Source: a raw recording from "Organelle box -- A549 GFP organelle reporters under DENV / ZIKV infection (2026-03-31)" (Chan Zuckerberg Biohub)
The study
Live A549 human lung adenocarcinoma cells, each well carrying one GFP-tagged organelle marker, were imaged in 3D every 6 hours on a spinning-disk confocal under four conditions: two uninfected replicate wells, Dengue virus and Zika virus. The collection allows organelles to be compared between infected and uninfected wells over time.

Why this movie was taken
It is one uninfected control field (well A1), one of 18 control fields with this marker; 9 Dengue and 9 Zika fields share its layout and fixed contrast. Nobody chose it for what it shows. Left: GFP-tagged SEC61B, an endoplasmic reticulum marker, as the archive's maximum projection, which may not span the whole cell depth; gamma 0.7, and the brightest parts can saturate. Right: the same field in label-free phase, one plane, reconstructed from brightfield. Scale 0.352 µm per pixel. There are only 4 frames, at 0, 6, 12 and 18 h after the first, so cells can move, divide or detach unseen in between. Bleaching, drift and focus were not corrected. The machine-predicted nucleus and membrane channels are not shown.

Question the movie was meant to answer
Without virus, what do the cells and their SEC61B signal look like over 18 h, and what, if anything, changes, as a baseline for the infected wells?

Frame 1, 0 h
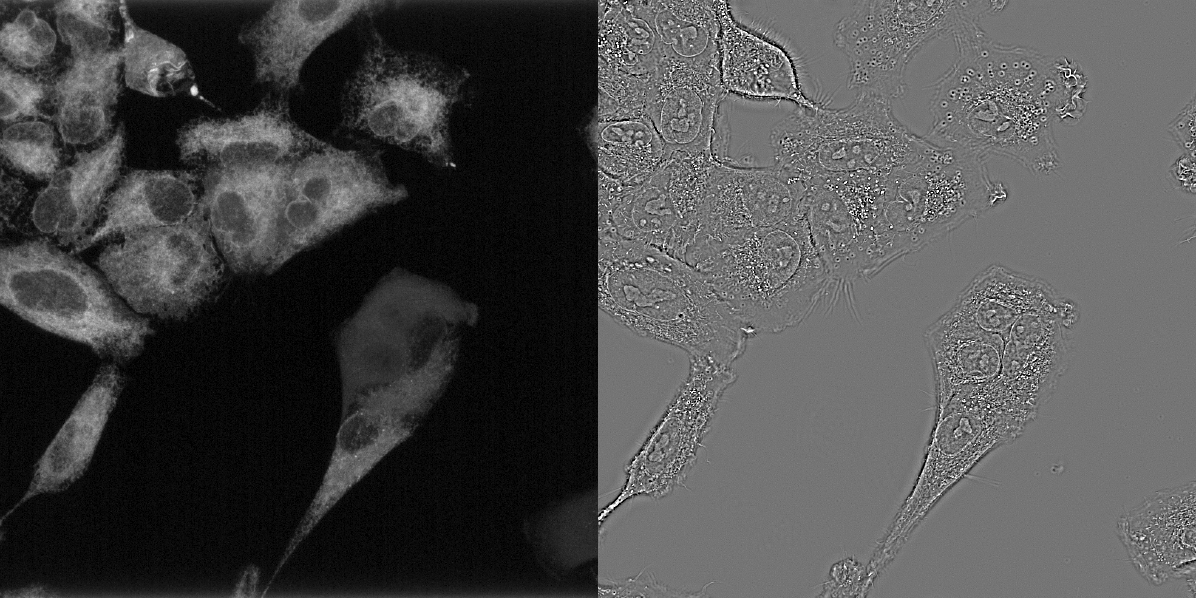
SEC61B is a tail-anchored subunit of the Sec61 translocon, the channel through which ribosomes thread new secretory and membrane proteins into the endoplasmic reticulum. Its GFP tag therefore outlines one continuous membrane system: the nuclear envelope, dense perinuclear sheets and a peripheral tubule network that microtubules and shaping proteins spread outward. Flaviviruses are known to remodel this membrane into replication compartments, so these uninfected cells show how much the ER varies without virus.

At 0 h most cells are well spread and appear to be in interphase, with nucleoli visible in phase. Their ER rims the nuclei, is densest beside them and thins into a lacy edge. The cells form a loose epithelial island with open substrate around it, and elongated cells with long tails lie outside, probably migrating.

The baseline is already uneven. In the elongated group below the island, one part carries only faint, smooth signal although phase shows nucleated cells there, probably because they express little tagged protein. A compact cell at the island's upper edge has bright, ribbon-like ER and a bright knob at its tip, perhaps from retraction or stress. A neighbour across the gap contains many round vesicles or droplets, and one island cell has a lobed or double nucleus. Such features alone cannot be taken as signs of infection.

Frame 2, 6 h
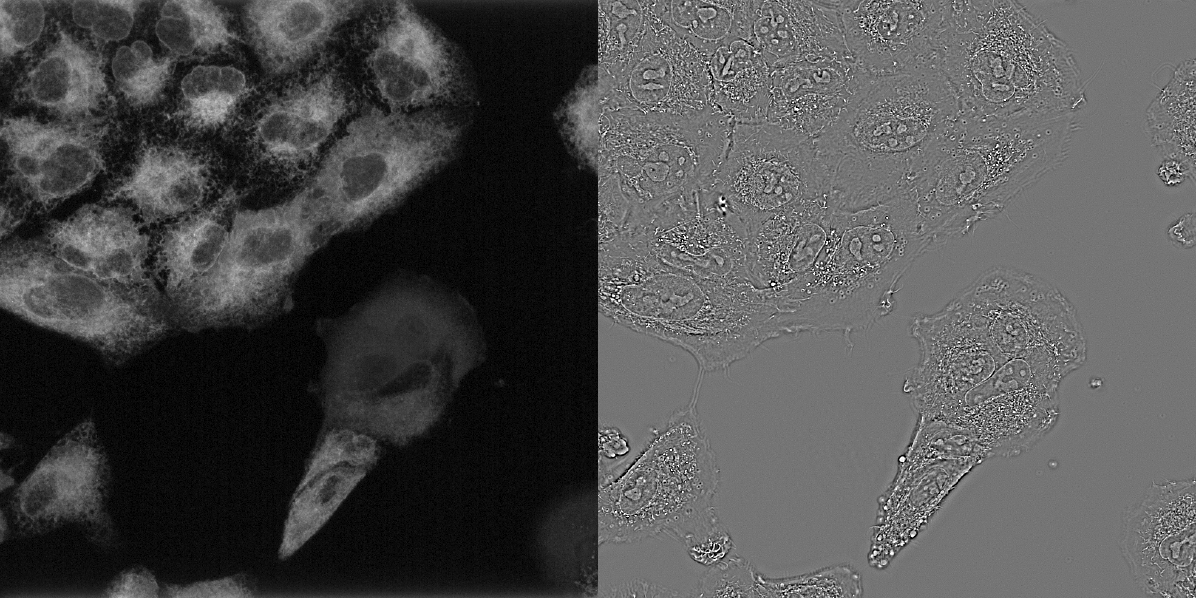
The island's cells have closed ranks into a nearly continuous sheet, filling the gaps seen at 0 h, and a smooth, broad margin now faces the open substrate. Cells cover about 60% of the field, against half at 0 h. Migration and spreading probably did most of this; no mitosis is caught, and most individuals cannot be matched across 6 h.

Many interior cells now hold a dense ER mass beside the nucleus and a sparse tubule mesh reaching toward their neighbours. Flattening probably spreads the peripheral network thin enough to resolve, though focus could contribute. Cells at the margin keep a denser, more even ER. Several nuclei are indented or lobed, often against the ER mass, so this shape also belongs to the uninfected baseline.

Below the island, division has probably added a cell. Where one cell trailed a long process beside the faint cells, two bright cells, each with its own nucleus, now lie pressed together across a thin cleft in a shared short spindle. A tailed cell that rounded up, split and has only begun to respread would look like this, though a cell arriving unseen is not excluded. The two faint cells have spread yet stay dim and smooth, supporting persistently low tag expression. The bright, knobbed cell can no longer be identified, so its fate is unknown.

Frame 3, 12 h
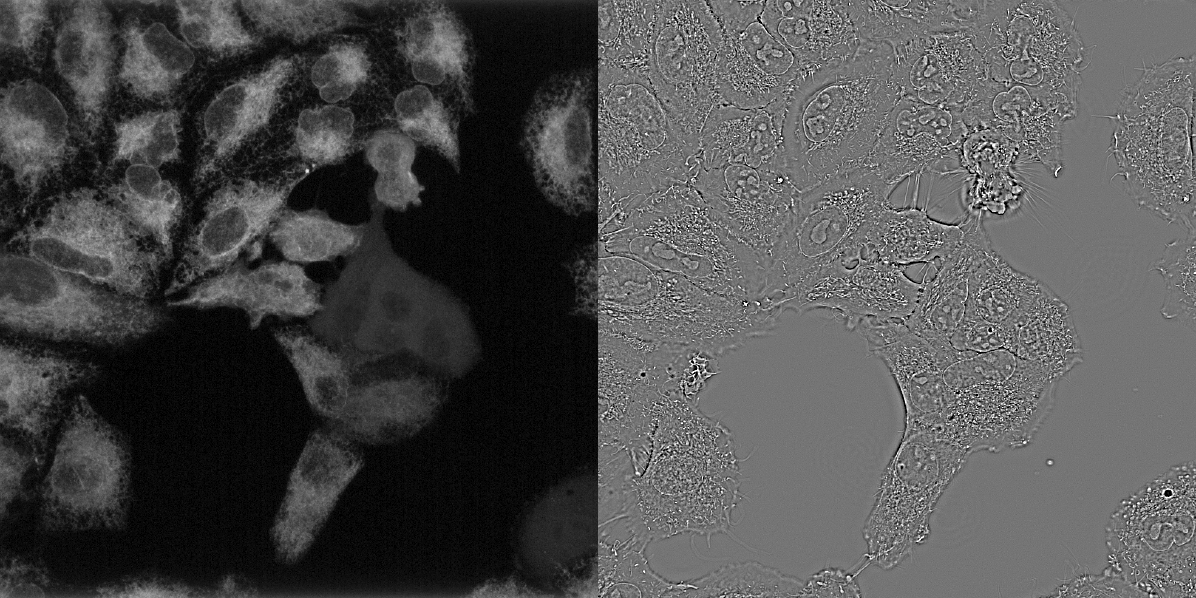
Division now appears as a likely source of the sheet's rearrangement. At its outer edge a rounded cell is pinched at the waist into two lobes, blebs at one pole and is tied to the substrate by fibres fanning out on both sides. Cells entering mitosis pull in their margins but stay attached by such retraction fibres, along which the daughters later respread (PMC7614879). Late division is therefore the likeliest reading, though a dying, blebbing cell is not excluded. Nearby, two compact cells carry dense, even ER with little resolvable mesh, and may be daughters of another recent division. Broad, flat cells held this margin at 6 h, so their rounding probably opened the small gaps, crossed by thin strands, that now lie where the sheet has met the faint group. Flatter interior cells keep a perinuclear mass and open tubules, supporting a link between cell shape and ER appearance.

The faint group has itself grown: where two dim nucleated cells lay at 6 h there are now four, all smooth and dim. Division is likelier than arrival, since the only other dim cell in view is still at the far edge of the field, where it has been since 0 h. Weak tag signal would then be passed on to daughters.

The two cells of the former spindle have separated; one has broadened and the other stretched along the faint group. One interior cell has small ER-rimmed bodies beside its nucleus, possibly micronuclei, nuclear lobes or vacuoles.

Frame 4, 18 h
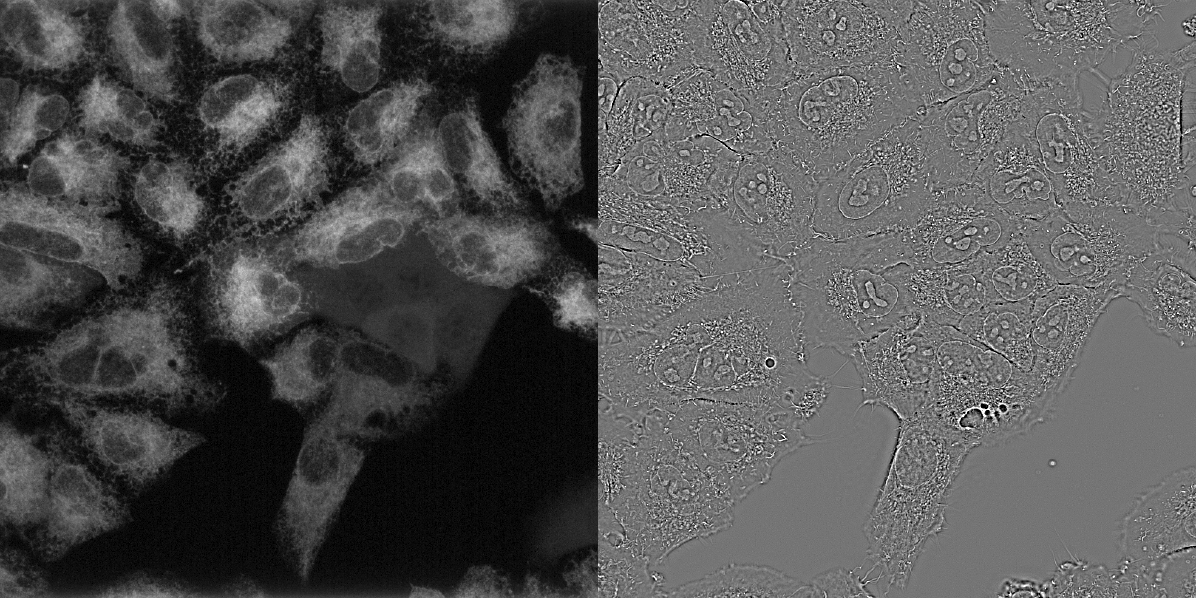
Cells have respread over the 12 h openings, and cells now cover more than four-fifths of the field. Spread cells occupy the gaps beside the faint group and the strands there are gone, so those openings were transient. The cell across the open space has made contact with the sheet, although a small strand-crossed gap remains beside it and another lies at the margin near the faint group, so closure is still incomplete. Where compact cells with dense, even ER stood, flatter cells show perinuclear masses and open tubules, as expected if daughters flattened after division, although identities are uncertain.

The rounded, two-lobed cell is gone, and no debris marks its place. Spread cells lie there, one with a deeply notched or paired nucleus, so completed division and respreading look likelier than death on the spot, but detachment remains possible.

The four faint cells are still dim and smooth. Their signal is weaker over the nuclei, which argues against it being mainly free GFP, since that would enter the nucleus. Below them, a cell with weak but meshed ER has gained a cluster of vacuoles or droplets, matched by voids in its ER. Lobed or double nuclei recur, and the former spindle cell trails a tail again. Without virus, then, ER layout varies strongly between cells and with spreading, yet no field-wide reorganization appears over 18 h.

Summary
SEC61B belongs to the translocon that feeds new secretory and membrane proteins into the ER, so its tag follows the nuclear envelope, perinuclear ER and peripheral network of each A549 cell. These uninfected cells kept this layout while the population filled its space, from about half of the field at 0 h to more than four-fifths at 18 h. At 0 h they formed a loose island with tailed, probably migrating cells outside. By 6 h the island was nearly continuous, many interior cells had a dense ER mass beside the nucleus and open tubules toward their neighbours, and one tailed cell had apparently become two. At 12 h the sheet met the faint group below; a rounded, two-lobed cell with retraction fibres, probably dividing, and two compact cells with even ER lay near strand-crossed gaps, and two faint cells had become four. By 18 h spread cells filled those gaps. Crawling and spreading, with division adding cells, probably drove this; no division was followed from start to end. Cell shape and ER appearance tended to change together, probably because flattening spreads the peripheral tubules into a thin layer.

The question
The movie answers partly. All four frames show that, without virus, the SEC61B-marked ER keeps nuclear rims, reticular perinuclear masses and peripheral mesh, with no field-wide collapse or new type of compartment. What changes is cell number, cover and arrangement: the sheet closes (0 to 6 h), opens at one edge beside rounded cells (12 h) and largely recloses (18 h). The perinuclear masses do not saturate here in any frame. In one Dengue and one Zika field viewed for comparison, many cells gain compact, very bright bodies beside the nucleus by 12 to 18 h, resembling the ER concentrated into perinuclear replication compartments in other work (PMC10754076). Compactness and brightness, rather than a perinuclear mass as such, are therefore the features to score. Compact dividing or respreading cells, lobed nuclei, vacuoles and very dim cells all occur without infection, so wells should be compared by how often each appears, at matched spreading and crowding. One field, few traceable cells, 6 h gaps and uncorrected bleaching and focus prevent firm rates; the signal itself shows no steady trend.

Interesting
Dim, smooth cells persist in all four frames beside bright neighbours, at a nearly steady level, and number two, two, four and four. The likeliest reading is that dim cells divided and passed on a silenced, lost or weakly expressed tag. The residual signal, weaker over nuclei, may be autofluorescence or sparse tagged ER rather than mainly free GFP. I am confident of the persistence and the count, not the cause. Sorting dim cells, genotyping them and staining for GFP and SEC61B would separate these.

Nuclei are often indented or lobed beside the dense ER mass, most clearly at 6 h and again at 18 h. Forces around the centrosome could dent them, or past mitotic errors could have shaped them. The association is moderately convincing; its cause is open. Labelling lamin, centrosomes and DNA, then depolymerising microtubules, would test it.

Round vesicles or droplets are conspicuous in at least two neighbouring cells at 0 h, and at 18 h a cluster with matching ER voids appears in another. They could be lipid droplets, swollen endolysosomes or surfactant-like storage bodies. Their presence is clear, their identity unknown; neutral-lipid dye, LAMP1 and dextran uptake would distinguish them.

